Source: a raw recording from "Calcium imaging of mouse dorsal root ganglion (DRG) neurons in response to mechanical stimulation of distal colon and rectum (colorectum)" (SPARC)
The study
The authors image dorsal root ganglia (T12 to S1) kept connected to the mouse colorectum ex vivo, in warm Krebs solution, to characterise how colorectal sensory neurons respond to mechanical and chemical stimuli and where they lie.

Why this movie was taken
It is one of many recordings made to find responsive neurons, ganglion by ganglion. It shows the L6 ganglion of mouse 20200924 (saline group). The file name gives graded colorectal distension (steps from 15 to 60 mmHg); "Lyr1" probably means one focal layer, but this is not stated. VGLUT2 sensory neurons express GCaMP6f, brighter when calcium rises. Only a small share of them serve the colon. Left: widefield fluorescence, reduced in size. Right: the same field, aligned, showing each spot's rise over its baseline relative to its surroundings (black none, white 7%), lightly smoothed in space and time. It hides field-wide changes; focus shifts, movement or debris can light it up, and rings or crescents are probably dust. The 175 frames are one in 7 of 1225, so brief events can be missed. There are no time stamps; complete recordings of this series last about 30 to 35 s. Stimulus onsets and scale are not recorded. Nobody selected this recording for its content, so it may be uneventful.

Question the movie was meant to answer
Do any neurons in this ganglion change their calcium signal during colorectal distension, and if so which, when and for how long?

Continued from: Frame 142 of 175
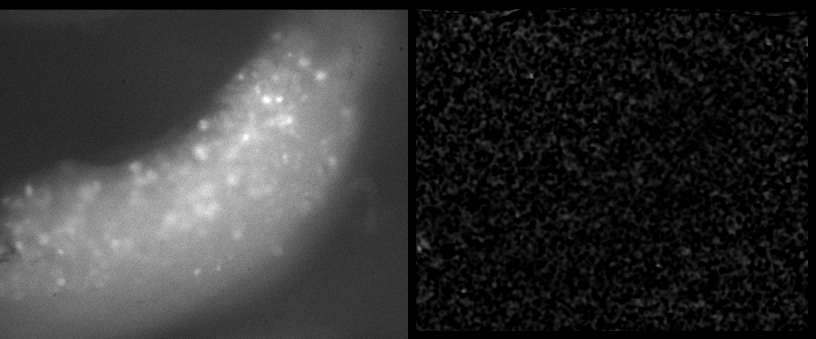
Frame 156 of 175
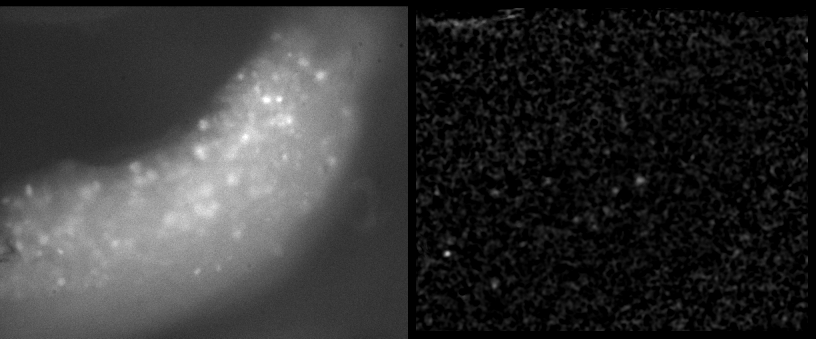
The neuron near the ganglion's lower end fires a burst of its own. Its GCaMP6f signal is absent at frame 147, strong at 149, brightest around 151 to 154 and weaker at 156. If the recording lasts about 30 s, that is a rise within roughly 0.3 s and a plateau of nearly a second, suggesting calcium entry during repeated spiking and then the start of clearance.

The tissue drifts only slowly meanwhile, and a few mid-ganglion somata emerge faintly and gradually, as expected of refocusing. The lone soma's abrupt rise and earlier fade do not follow that drift. It is the same cell that was active around frames 25, 68, 98 and 132, and positions like this one have found it both dark and bright, so the dark material beside it cannot easily explain the change.

This burst comes without any new shift, roughly 3 s after the ganglion was released. If the shifts mark pressure steps, it is spontaneous firing or an after-response, not a direct answer to stretch.

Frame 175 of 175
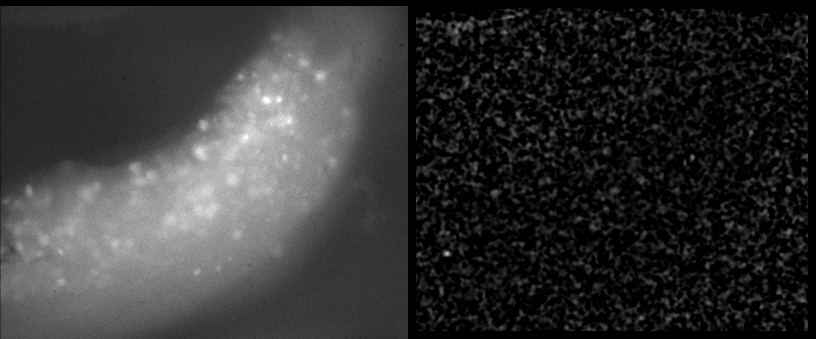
The neuron near the ganglion's lower end probably keeps firing, with at least one lull. Its GCaMP6f signal dims at frame 159, recovers by about 165 and stays prominent to the end, so the weakening at 156 began only a brief dip, not lasting clearance. If the recording lasts about 30 s, the dip and recovery take about a second, and the renewed signal lasts nearly 2 s. Calcium falling between spike trains and then re-entering would fit.

The tissue stays almost still, and a mid-ganglion soma holds its signal through the dip, so a shared focus change explains it poorly. The small soma elsewhere at this end also flickers, with separate peaks near frames 160, 166 and 171, about a second apart, as low-rate spikes would produce. The mid-ganglion cells fade by 175, but noise also rises there, so I would not read that as calcium clearance.

The recording ends with three candidate active neurons: this one, the small flickering cell and the early marginal cell, now silent. Two of them are firing with no shift under way, so not all their activity needs distension. No group recruitment appears.

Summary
L6 sensory somata relay signals from peripheral endings. Colonic stretch should open mechanically gated channels, and spikes invading a soma admit calcium that brightens GCaMP6f.

The ganglion was pulled four times and held each time (frames 18 to 35, 42 to 64, 83 to 96 and 105 to 129), each pull larger than the last: about 2, 2.5 and 4 times the first. Two other recordings of this ganglion under the same stimulus repeat that graded series. In published work on this type of preparation, distension rises through 15, 30, 45 and 60 mmHg in 5 s steps (PMC6513768), so these pulls very probably mark the steps. A 5 s step then spans about 25 frames, or 0.2 s per frame.

Three neurons changed on their own. The marginal neuron flared before the first pull, held a plateau during it (frames 26 to 36), burst as the second and third began (43 to 44, 84) and late in the second and fourth (63 to 64, 121, 126 to 130). A soma near the lower end fired within the first pull (20 to 35), peaked around the end of the second, third and fourth (68, 98, 132) and fired without a pull from 148 to the end. A small soma elsewhere at that end flickered from about frame 20, with pauses between the first pulls.

Most other change followed displacement. Mid-ganglion somata dimmed and two outer-margin somata sharpened with each pull. That is refocusing.

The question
The movie answers partly. Three neurons probably change their calcium signal, and some of it is timed to the probable steps: the lower-end soma rises about 0.4 s after the first pull, and the marginal neuron bursts at the start of the second and third. In another focal layer, where the first pull came about 2 s earlier, the lower-end soma rose earlier too, which strengthens the link. It is not proof, because all three cells were also active away from the pulls, and no pressure is recorded.

No group recruitment or stepwise increase appears. The largest pull blurs much of the ganglion, so missing responses then mean little. One focal layer and skipped frames also mean that silence here does not show that L6 lacks colonic afferents; other work places most recorded lumbosacral colorectal afferents in L6 (PMC6513768).

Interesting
1. The lower-end soma looks like a stretch-sensitive afferent with ongoing firing. It fired in the first pull, and late in pulls or after release in the others. Similar displacement found it both dark and bright, so position alone does not explain it. I am fairly confident that it was active, moderately that distension contributed. Timed distensions with a calcium-insensitive reference fluorophore, plus retrograde labelling from the colon, would test both its drive and its target.

2. The marginal neuron combined spontaneous-looking flares, one plateau and short bursts near pull onsets. Its bursts were irregular, so a fixed 2 s rhythm is not supported. It may be a rapidly adapting afferent with background firing, or a cell made irritable by dissection. Confidence in the larger early events is high, in the later small ones moderate. Full-rate imaging without distension, then blocking its peripheral input, would separate these.

3. Distension probably tugs the ganglion through its attached nerve, and perfusion is unlikely to produce the same rising series in repeated recordings. The movement therefore gives stimulus timing, but also creates false responses by refocusing. Recording colonic pressure with the video would confirm the timing, and a dye that ignores calcium would remove the false ones.

